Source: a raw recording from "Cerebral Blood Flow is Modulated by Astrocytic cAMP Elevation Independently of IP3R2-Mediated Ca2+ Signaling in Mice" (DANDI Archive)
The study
The authors ask whether raising cAMP in mouse cortical astrocytes, which wrap the brain's blood vessels, affects vessel diameter, and whether IP3R2-dependent calcium release is needed. bPAC, a bacterial enzyme that makes cAMP under blue light, is expressed in astrocytes by AAV. Controls, IP3R2 knockouts, startle and whisker stimulation serve as comparisons.

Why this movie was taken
It is one of many recordings of bPAC or control mice given a 1 s blue-light pulse; it was not chosen for its content and may be uneventful. Awake female, 12 weeks; the file lists an Itpr2 (IP3R2) mutant strain, but the caption does not say whether this animal is a knockout. Somatosensory cortex from above, one-photon macroscope. Left: albumin-mScarlet in blood plasma (vessels bright). Right: smoothed change from the first 14 s, -5% black to +5% white, mid-grey none; bright lines on both walls mean widening, dark lines narrowing, one of each movement. Clip 0-89.4 s, 150 frames, three raw frames (5 Hz) averaged into each. Blue light 14.2-15.2 s; its leak may dim all vessels. Small sideways shifts and broad brightness changes were corrected; background bleaching can slowly brighten all vessels. Scale not recorded; astrocytes and cAMP are not shown.

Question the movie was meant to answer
Do surface vessels change in width or brightness after the blue-light pulse, and if so which, when and in what direction?

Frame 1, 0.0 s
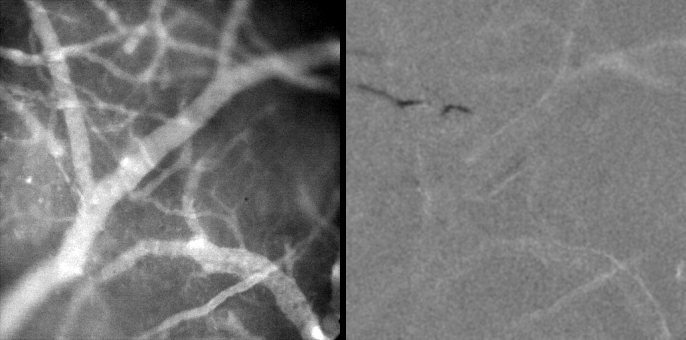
The pial vessels on the surface of an awake mouse's somatosensory cortex carry plasma labelled with albumin-mScarlet, which red cells exclude, so the signal reports lumen width and plasma content. The broad trunk with several branches could be an artery distributing blood or a vein collecting it: branching alone doesn't decide, and flow direction isn't visible. The same holds for the wide curved vessel and for the thin, even-calibre vessels that pass over both. Arterioles set their calibre through smooth muscle, which responds to neurons, endothelium and blood pressure, while veins mostly follow passively. Astrocyte endfeet wrap the vessels that dive into the tissue. In about 14 s, blue light should make bPAC produce cAMP in those unseen astrocytes, testing whether this changes upstream vessel tone and, depending on genotype, whether IP3R2 calcium release is required.

For now the circulation is unstimulated but not perfectly still. Faint bright lines along the trunk and the lower vessels suggest slightly more plasma signal or width than the baseline average, while a paired dark and bright line beside the trunk indicates a small shift. Two short stretches of a thin winding vessel are distinctly dark, holding less labelled plasma than their baseline average, perhaps from passing packed red cells, altered flow or brief narrowing. This variability is the background any response must exceed.

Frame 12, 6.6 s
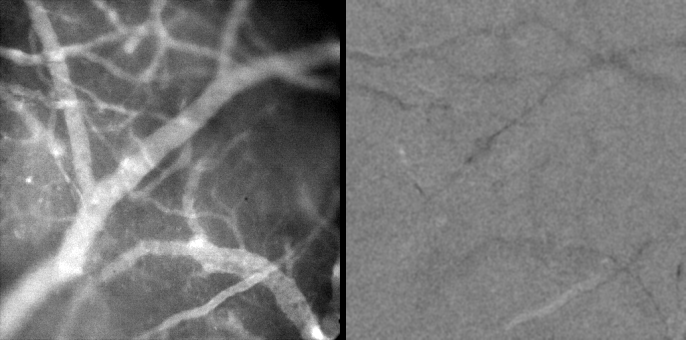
The unstimulated circulation keeps fluctuating, but no vessel shows a sustained change in width; the trunk and curved vessel vary by only about 1% around their mean calibre. The thin winding vessel that was dark at the start brightens along part of its length by about 4 s, darkens strongly again near 5.4 s and has mostly recovered by 6.6 s. This recurrence favours varying red-cell and plasma content, as cells exclude the labelled albumin, over a lasting constriction; brief partial narrowing remains possible.

The thin vessel crossing the wide curved one likewise turns from dark to bright across its lumen within about 0.6 s and is bright again now. Smooth muscle usually changes calibre more gradually, so uneven haematocrit or flow is the likelier cause. The trunk now carries a dark line along one side, continuous with its upstream branches, without a matching line on the other wall. It measures some 2% narrower at this moment, hardly beyond its usual jitter, so slight movement of that wall explains the line without needing a separate stream of cells. A light-evoked response must outlast these brief swings and move both walls of a vessel.

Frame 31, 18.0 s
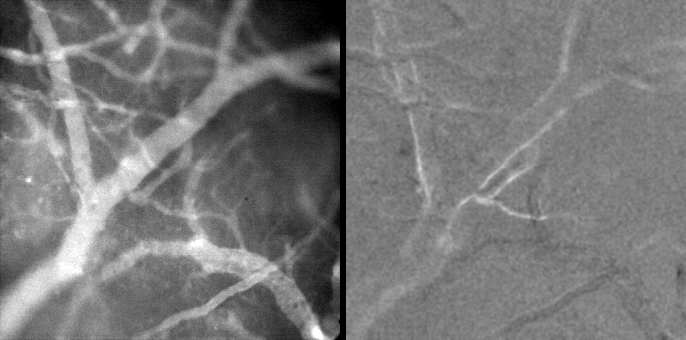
The trunk and its branches are slightly wider about 3 s after the light, by some 3-5% of their resting calibre, which is more than their jitter before it. Before the pulse the circulation was close to baseline apart from brief flickers in thin vessels. During the pulse nearly all vessels dimmed together, which fits light leak rather than constriction. By 16.2 s most of that had gone; the curved vessel then measured about 2-3% narrower, a small dip that leftover leak could exaggerate.

By 17.4-18.0 s bright lines follow one margin of the left branch, part of the trunk and two small vessels joining it. The lines are uneven because the tissue also shifts slightly, but the distance between the walls increases in all these segments together, while the curved vessel stays about 1% below its resting width. A quick, shared widening confined to one branching tree is what relaxing smooth muscle in a pial artery would do, so the trunk may be arterial. A pressure rise or plasma-rich flow along its margins is the alternative. The thin vessel crossing the curved one is darker but no narrower. A flash can also startle an awake mouse, so cAMP isn't established as the cause.

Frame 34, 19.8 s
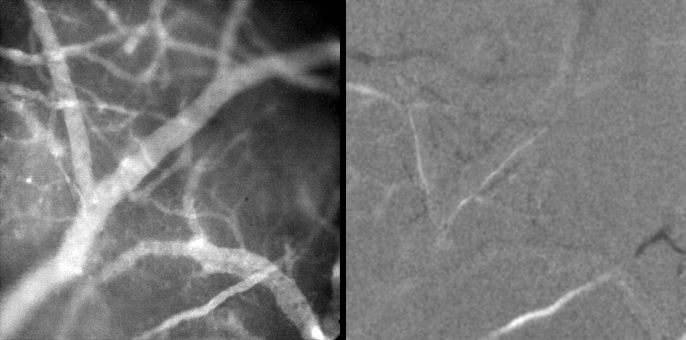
The first widening of the trunk and its branches is already ebbing about 5 s after the pulse. It held near 4-5% until 18.6 s and is down to 1-2% by 19.8 s, with the lines on the small vessels beside the trunk fading too. Such a short event fits a startle-like vasomotor or pressure change as well as any direct effect of cAMP.

Blood composition is meanwhile redistributed in the thin vessels. The one crossing the wide curved vessel, dark until 18.6 s and nearly neutral at 19.2 s, brightens across its whole lumen by 19.8 s, while its apparent continuation beyond the crossing, together with a side branch, darkens. Opposite changes in adjoining segments and a reversal within about a second fit plasma-rich and cell-rich blood occupying different stretches better than a shared dilation. Uneven red-cell splitting at junctions or an altered flow path could produce this. The winding vessel passing over the left branch also brightens in its outer part by 19.2 s. Similar swings preceded the light, so these flickers don't point to cAMP.

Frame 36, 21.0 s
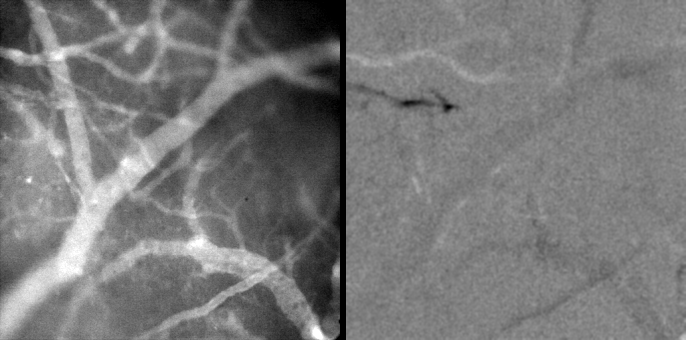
Plasma and red cells keep being reshuffled among the thin vessels about 6 s after the pulse, while the trunk, its branches and the curved vessel are back at their resting calibre, within about 2%. The early widening therefore lasted only some 3 s.

The winding vessel that passes over the left branch turns from bright to strongly dark within 0.6 s and stays dark at 21.0 s, when a side branch darkens too. The dark stretch continues on the far side of the left branch, so this vessel probably crosses rather than joins it. Packed red cells replacing plasma explain so abrupt a reversal better than smooth muscle does, although local narrowing isn't excluded.

The sinuous vessel above turns from faintly dark to bright along its whole visible length between 20.4 and 21.0 s, too quickly for this sampling to show which way the plasma travels. In the thin vessel crossing the curved one, the bright stretch shifts toward the crossing by 20.4 s, then turns dark by 21.0 s, so its brightening was not sustained dilation but the passage of plasma-rich blood. None of this implicates cAMP.

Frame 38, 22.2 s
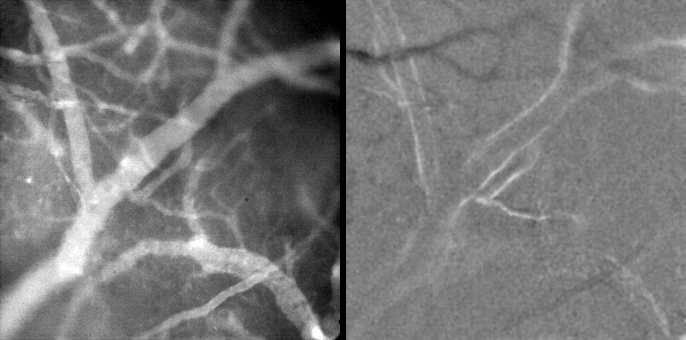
The trunk and its branches widen together again about 7 s after the pulse, more than the first time: the left branch by about 7%, the middle trunk by 6% and the upstream branches by 4-5%. The lines on both walls of the left branch and both sides of the trunk show this directly, and the small side vessels joining the trunk brighten in step, faintly by 21.6 s and clearly by 22.2 s. The curved vessel gains only about 1%.

A rapid change shared by one whole tree and absent from a neighbouring vessel of similar size suggests two vessel types, with an artery relaxing in the trunk and a less responsive vein in the curved vessel. A passing rise in pressure is less likely to spare the neighbour, but the onset within about a second is quick for smooth muscle, so pressure or movement may add to it.

The sinuous vessel has turned dark within 0.6 s, first and most strongly at its outer end, as if cell-rich blood were entering there. The vessel crossing the curved one is only slightly dark. Neither narrows along with its darkening in a way that would show constriction. Whether the widening lasts will matter more than its start.

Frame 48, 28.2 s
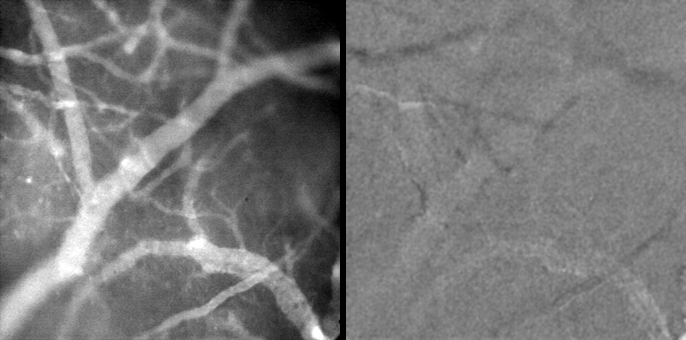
The second widening of the trunk tree lasts about 5 s and then ends. The left branch, trunk and upstream branches stay some 2-7% above resting calibre from 22.2 to 27.0 s, waxing and waning, and by 28.2 s they are at or about 1% below it. The curved vessel does not copy these swings: it gains 2-3% slowly by 27 s, brightens faintly within its lumen, and is only partly back by 28.2 s. Fast swings in one tree and a smaller, slower drift in the other fit an artery and a vein that follows its inflow, although changed plasma content may contribute.

The winding vessel changes independently of the left branch beneath it. The branch keeps its bright margin while the winding vessel is dark at 24.0 and 26.4 s, and loses it while the winding vessel's outer part is bright at 28.2 s, so one does not feed the other.

The thin vessel crossing the curved one stays slightly darker throughout but keeps its width within about 1%, which argues for cell-rich blood, or a small displacement, over constriction. The sinuous vessel is dark again. The short duration gives no link to cAMP.

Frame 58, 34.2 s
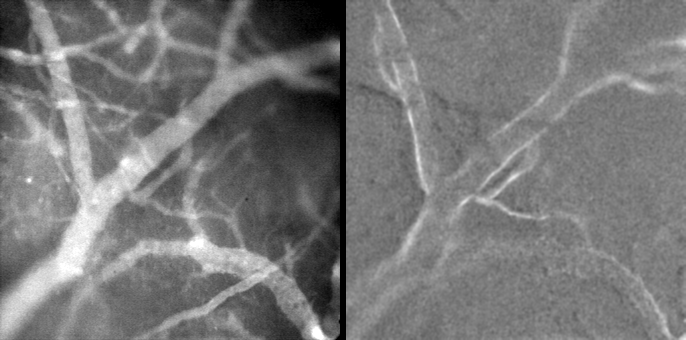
The trunk and its branches are widening strongly about 19 s after the pulse, the largest change so far. A small rise of 2-3% at 29.4 s fades by 30.6 s; then, from 33.6 to 34.2 s, the left branch jumps from about 4% to 10% above resting calibre, and the trunk and its upstream branches reach 5-8%. Bright lines return along both margins without dark partners, so the tissue has not simply shifted, and the small side vessels joining the trunk brighten with them.

The curved vessel gains only 1-2%, and its brighter margin lies mainly on one side, so a small local shift accounts for most of what shows there. This difference again fits dilation of an arterial tree beside a vein. In other awake mice, locomotion drives robust dilation of cortical arteries (PMC7556878), so arousal or movement is a strong candidate; delayed signalling from astrocytes is another. The abruptness suggests that a pressure change or movement may sharpen the onset.

The thin vessel crossing the curved one is near baseline in brightness and unchanged in width. The winding vessel brightens near 31.8 s and is dark by 33.0 s, still behaving as a conduit of alternating plasma and packed cells.

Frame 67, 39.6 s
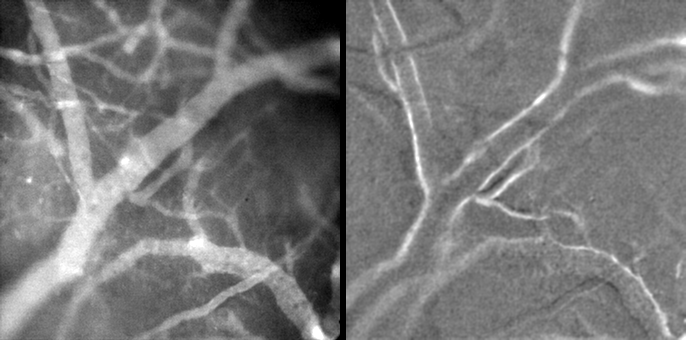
The trunk and its branches reach their widest about 24 s after the pulse: the left branch is some 18% above resting calibre, the middle trunk 15%, the lower trunk 12% and the upstream branches 10-13%. The widening eases to about 4-8% at 36.0 s, then rebuilds over some 3 s, with bright lines flanking both walls over long stretches and no dark partner opposite. The walls stay sharp, so this is not a loss of focus, and the small tissue shifts could not stretch one tree so much.

The curved vessel begins to follow, but later and less, reaching 3-5% as the trunk peaks. Quick, large swings in the trunk tree and a delayed, smaller rise in its neighbour fit a dilating artery and a vein distending with the extra inflow, since veins are generally thought to respond mainly to pressure (PMC11931294).

The thin vessel crossing the curved one keeps its width; its darker edge belongs to a sideways shift of this region. The winding vessel is dark in its outer part but bright where it crosses the left branch, so its blood content varies without a calibre response. Astrocytic cAMP could cause a dilation this slow, and so could arousal; this recording alone cannot separate them.

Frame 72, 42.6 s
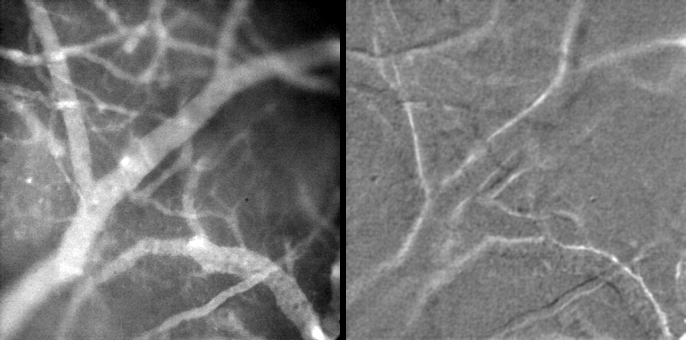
The trunk and its branches are narrowing from their peak about 27 s after the pulse, but remain clearly dilated. Within 3 s the left branch falls from about 18% to 9% above resting calibre, the middle trunk from 15% to 8% and the lower trunk from 12% to 7%. The bright line along the trunk's lower margin has nearly gone while the opposite margin stays bright, because the tree has also shifted sideways; measured wall to wall, the widening persists. Partial recovery of smooth-muscle tone, or a fall in pressure as the mouse settles, would do this.

The curved vessel goes the other way, rising from about 3-5% to 4-6%, so it is still filling as the trunk eases. That lag makes it hard to explain both by one change in pressure or focus, and fits a vein following an artery.

The vessel crossing the curved one shows paired dark and bright edges without a change in width. Its dark edge and the curved vessel's bright edge are what a single local shift produces in two vessels running at an angle to each other, so the edge is not evidence of constriction. The cause of the dilation stays open.

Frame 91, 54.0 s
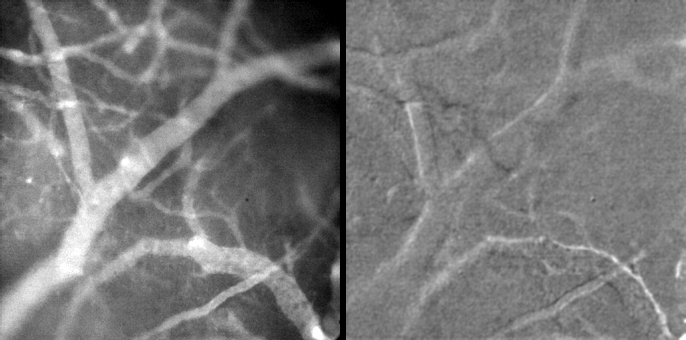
The trunk and its branches stay dilated for about 10 s more, swinging between roughly 5 and 13% above resting calibre until about 50 s, then ease to some 2-4% by 54.0 s, 39 s after the pulse. Their one-sided bright lines hide this, because a sustained sideways displacement cancels the line on the opposite wall. Meanwhile the curved vessel reaches its own maximum, 5-9% at 52.2 s, about 13 s after the trunk's, and still holds 4-6% at 54.0 s. Its course is smooth where the trunk's is jagged, as expected if a compliant vein integrates inflow from an artery whose tone keeps changing.

The curved vessel has its bright edge, and the vessel crossing it a dark edge, on neighbouring sides. One shift of this region by about a twentieth of the curved vessel's width explains both, so lasting plasma streams are not needed. The crossing vessel itself does not change in width.

By 54.0 s the winding vessel is dark along its inner stretch, and this darkness runs on across the trunk, while its outer part has just been bright and the crossing vessel is bright too. The thin vessels therefore don't constrict together; they carry different mixtures of cells and plasma.

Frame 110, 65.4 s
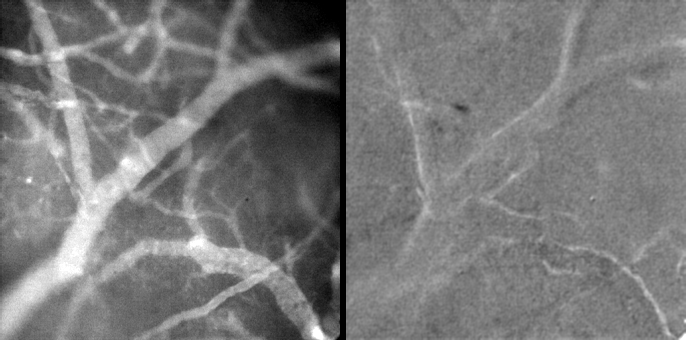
The trunk and its branches dilate once more within a slowly fading response, about 39-51 s after the pulse. They stay some 2-5% above resting calibre to 60.0 s, rise together to 5-10% at 61.2-61.8 s and drop to about 1% by 63.6 s, with the small side vessels brightening and fading in step. So quick a fall may include a pressure change or movement as well as returning smooth-muscle tone; a dark strip between the small side vessels at 61.8 s shows that movement contributes.

The curved vessel again does not copy the surge. It declines gradually from about 4-7% to 3-4% by 65.4 s. Its bright margin and the dark edge on the vessel crossing it fade together from 60.0 to 61.8 s, as the local shift that produced both partly reverses.

The winding vessel alternates throughout: its outer part is bright near 57.0, 59.4 and 63.0 s and dark between, so plasma-rich and cell-rich blood pass in succession every 2-4 s. Its crossing of the left branch tends to brighten 0.6-1.2 s before the outer part, suggesting that blood runs outward. Nothing here is sustained constriction, and the timing alone cannot tie the late surge to cAMP.

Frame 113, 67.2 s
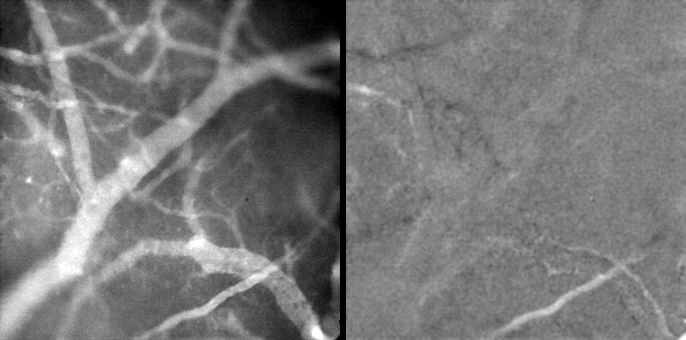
The dilation has largely ended in the trunk and its branches about 52 s after the pulse, and the curved vessel is following. The trunk tree still measures about 2-3% over rest in most segments at 66.0 s and is at baseline, within about 2%, by 67.2 s; the curved vessel drops from 3-4% to 1-2%. At 66.0 s the trunk's upstream part has a bright margin opposite a dark one, so a small tissue shift explains some of its remaining signal.

Plasma and red cells keep being redistributed in the thin vessels. The one crossing the curved vessel has only thin paired edges at 66.0 s and is nearly neutral at 66.6 s, then brightens across its whole lumen by 67.2 s, while its continuation beyond the crossing is slightly dark. This repeats the pattern at 19.8 s. Filling within 0.6 s, without two separate bright walls or a greater width, suggests plasma-rich blood rather than smooth-muscle relaxation. The winding vessel likewise brightens in its outer part by 66.6 s, after its crossing of the left branch brightened at 65.4 s, as thin branches nearer the trunk darken by 67.2 s. Because similar reversals preceded the light, they don't indicate a cAMP response.

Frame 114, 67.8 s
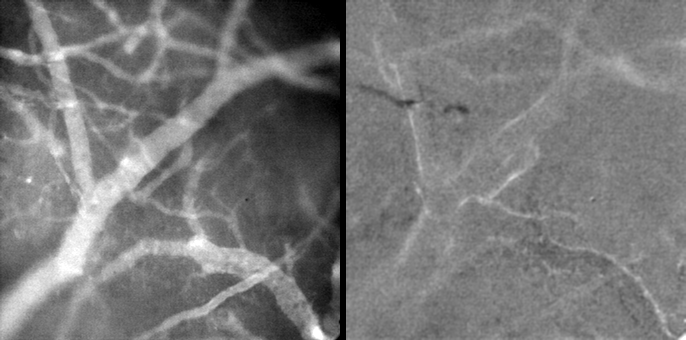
The trunk widens slightly and briefly, by about 2-3%, around 53 s after the pulse, as the thin winding vessel switches from plasma-rich to cell-rich blood. One small vessel beside the trunk and a thin branch joining it brighten along their length at the same moment, as they did during the earlier dilations, so the same tree is probably responding on a much smaller scale. The left branch brightens along one margin but its walls are hardly further apart, which makes slight movement the simplest reading of its line; a plasma-rich margin isn't excluded.

Within 0.6 s the winding vessel's outer part turns from bright to dark, with a second dark stretch beyond its crossing of the left branch. That reversal is faster than smooth muscle usually acts, so packed red cells replacing plasma remain likelier than constriction. The vessel crossing the curved one returns nearly to baseline, so its brightening was not sustained dilation. The curved vessel stays 1-4% above rest, still settling. A change this small lies close to the ordinary fluctuation before the light, and nothing links it to cAMP.

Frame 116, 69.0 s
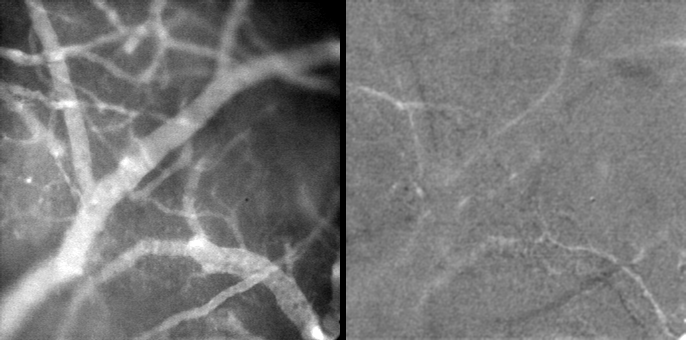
The thin winding vessel refills with plasma-rich blood about 54 s after the pulse. It is still dark along its length at 68.4 s, slightly less so in its outer part, and by 69.0 s the outer part and its crossing of the left branch are both bright, with the stretch beyond faintly so. The change is too quick for this sampling to show a moving front. In earlier cycles, such as 58.8 to 59.4 s and 61.8 to 63.0 s, the crossing brightened before the outer part, which suggests that blood runs outward, but repeating trains of plasma and cells sampled every 0.6 s can mislead. Whether the vessel is an arteriole, a venule or an overlying dural vessel therefore stays open.

The vessel crossing the curved one does the opposite, darkening slightly across its lumen by 69.0 s as its continuation stays slightly bright. Such opposed changes, without a loss of width, argue against a shared arteriolar response.

The trunk's small widening ebbs to about 1-2%, its small side vessels fade, and the left branch is back at resting calibre. Its weakening line gains a faint dark partner, so a small tissue shift contributes to what remains. Nothing here points to cAMP.

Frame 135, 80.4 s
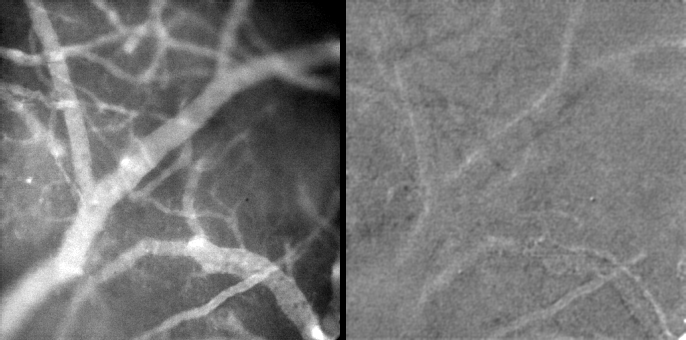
The circulation is back to small spontaneous swings about 57-65 s after the pulse. The trunk and its branches vary between roughly 2% below and 6% above resting calibre: mostly 2-4% wide at 70.8 s, at or below rest at 76.8 s, 1-6% wide again at 78.6 s and 0.5-3% at 80.4 s. Their one-sided lines strengthen and weaken with this, and dark lines on the trunk's opposite margin near 76.8 s show that movement contributes. The curved vessel declines smoothly from about 2-4% to 0.5-2%, completing its slow recovery.

The thin vessel crossing it has faint bright lines from 72.6 s that strengthen by 80.4 s, but its width stays within about 2% of rest throughout and is at rest at 80.4 s. Slightly more plasma in the lumen, together with a dark edge from displacement at 74.4 and 78.6 s, explains this without smooth-muscle relaxation.

The winding vessel is dark at 70.8 s, bright at its crossing and dark just beyond at 78.6 s, and its outer part brightens near 72.0, 76.2 and 79.8 s. This recurring alternation of plasma-rich and cell-rich blood continues without a lasting calibre change. None of these swings stands out from vasomotion or arousal.

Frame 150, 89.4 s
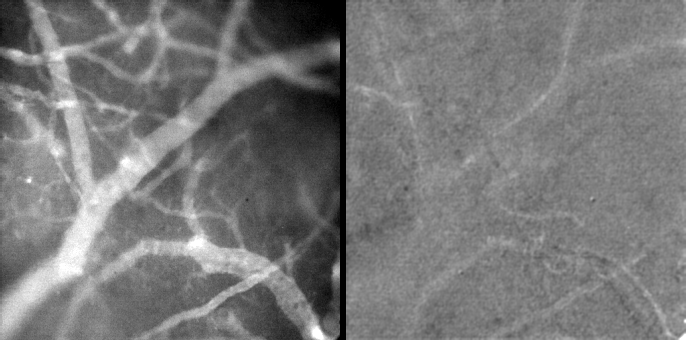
The surface circulation ends the recording near its resting calibre. The left branch, lower trunk and upstream branches lie within about 1% of rest at 89.4 s, the middle trunk is still about 2-3% wide, and the curved vessel is within 1%. The marked dilation of the trunk tree and the slower one of the curved vessel have therefore reversed, which shows a transient change in tone or filling, not a permanent one. The remaining faint one-sided lines, including a dark opposite margin upstream on the trunk at 85.2 s, mostly reflect tissue that has not fully returned to its starting position.

The thin vessel crossing the curved one keeps a constant width; its dark edge at 81.6 s and faint bright lines at 89.4 s are small displacements or changes in plasma content.

The winding vessel has a bright outer part and a dark inner stretch at 83.4 s. Its crossing of the left branch is bright at 86.4 s, dark at 87.6 s and partly bright again by 89.4 s, which favours alternating plasma-rich and cell-rich blood over smooth-muscle tone. About 74 s after the pulse, the earlier dilation is compatible with a slow cAMP effect or with arousal, and this recording alone cannot choose.

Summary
Pial arterioles set their calibre through smooth muscle, while veins mostly follow pressure and inflow. Plasma albumin-mScarlet reports both lumen width and plasma content, because red cells exclude it. Before the light, large vessels varied by only about 1% in width, while thin vessels already switched between dark and bright (0-6.6 s). Nearly all vessels dimmed during the pulse, as light leak would cause.

The broad trunk and its branches widened together, briefly at 18.0 s (3-5%) and 22-27 s (2-7%), then strongly from 34.2 s. They peaked at 39.6 s, at 10-18% above rest, stayed about 5-13% wide until 50 s, rose again to 5-10% at 61-62 s and were near rest by 67.2 s. The curved vessel widened later, more smoothly and less, reaching 5-9% near 52 s and recovering by about 80 s. The trunk tree is therefore probably arterial and the curved vessel a vein. The thin vessel crossing it flickered in brightness but never changed in width. By 89.4 s nearly all vessels were close to rest.

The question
Yes, surface vessels widened after the pulse. The trunk and its branches widened most, from about 19 s after the light, with a maximum 24 s after it; the curved vessel followed about 8-13 s later. Both recovered within the clip. Thin vessels changed only in brightness, in both directions. Two control recordings showed no comparable widening: most large-vessel segments stayed within about 3%. A vessel in another recording of this mouse widened by up to 10%, also at 35-40 s, and one in another bPAC mouse by 10-16% from 20 s. This supports a slow bPAC-related dilation but doesn't prove it: the recordings are few, genotype and behaviour are unknown, the baseline is only 14 s, and locomotion alone dilates cortical arteries in awake mice (PMC7556878).

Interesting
1. The trunk tree changed fast and in jagged surges, while the curved vessel rose smoothly and lagged. A vein filling in response to dilation of an artery would do this. I am fairly confident of the lag, moderately of the vessel types, because some trunk swings are fast enough to include pressure effects. Arterial labelling and flow-direction measurements would settle it.

2. The main dilation began 19 s after a 1 s pulse. Astrocytic cAMP may act slowly, or the mouse may have become aroused. Confidence is low in either cause. Repeated pulses with cAMP imaging, pupil and locomotion recorded together, in bPAC, control and IP3R2-knockout mice, would test this.

3. The thin winding vessel alternated between dark and bright, before and after the light, roughly every 2-4 s late in the clip, and its crossing of the left branch usually brightened before its outer part. Trains of packed red cells and plasma moving outward could explain this. I am moderately sure it is not mainly smooth-muscle tone, but less sure of direction or whether the vessel is pial or dural. Two-photon line scans with labelled red cells would measure haematocrit, velocity, depth and diameter together.

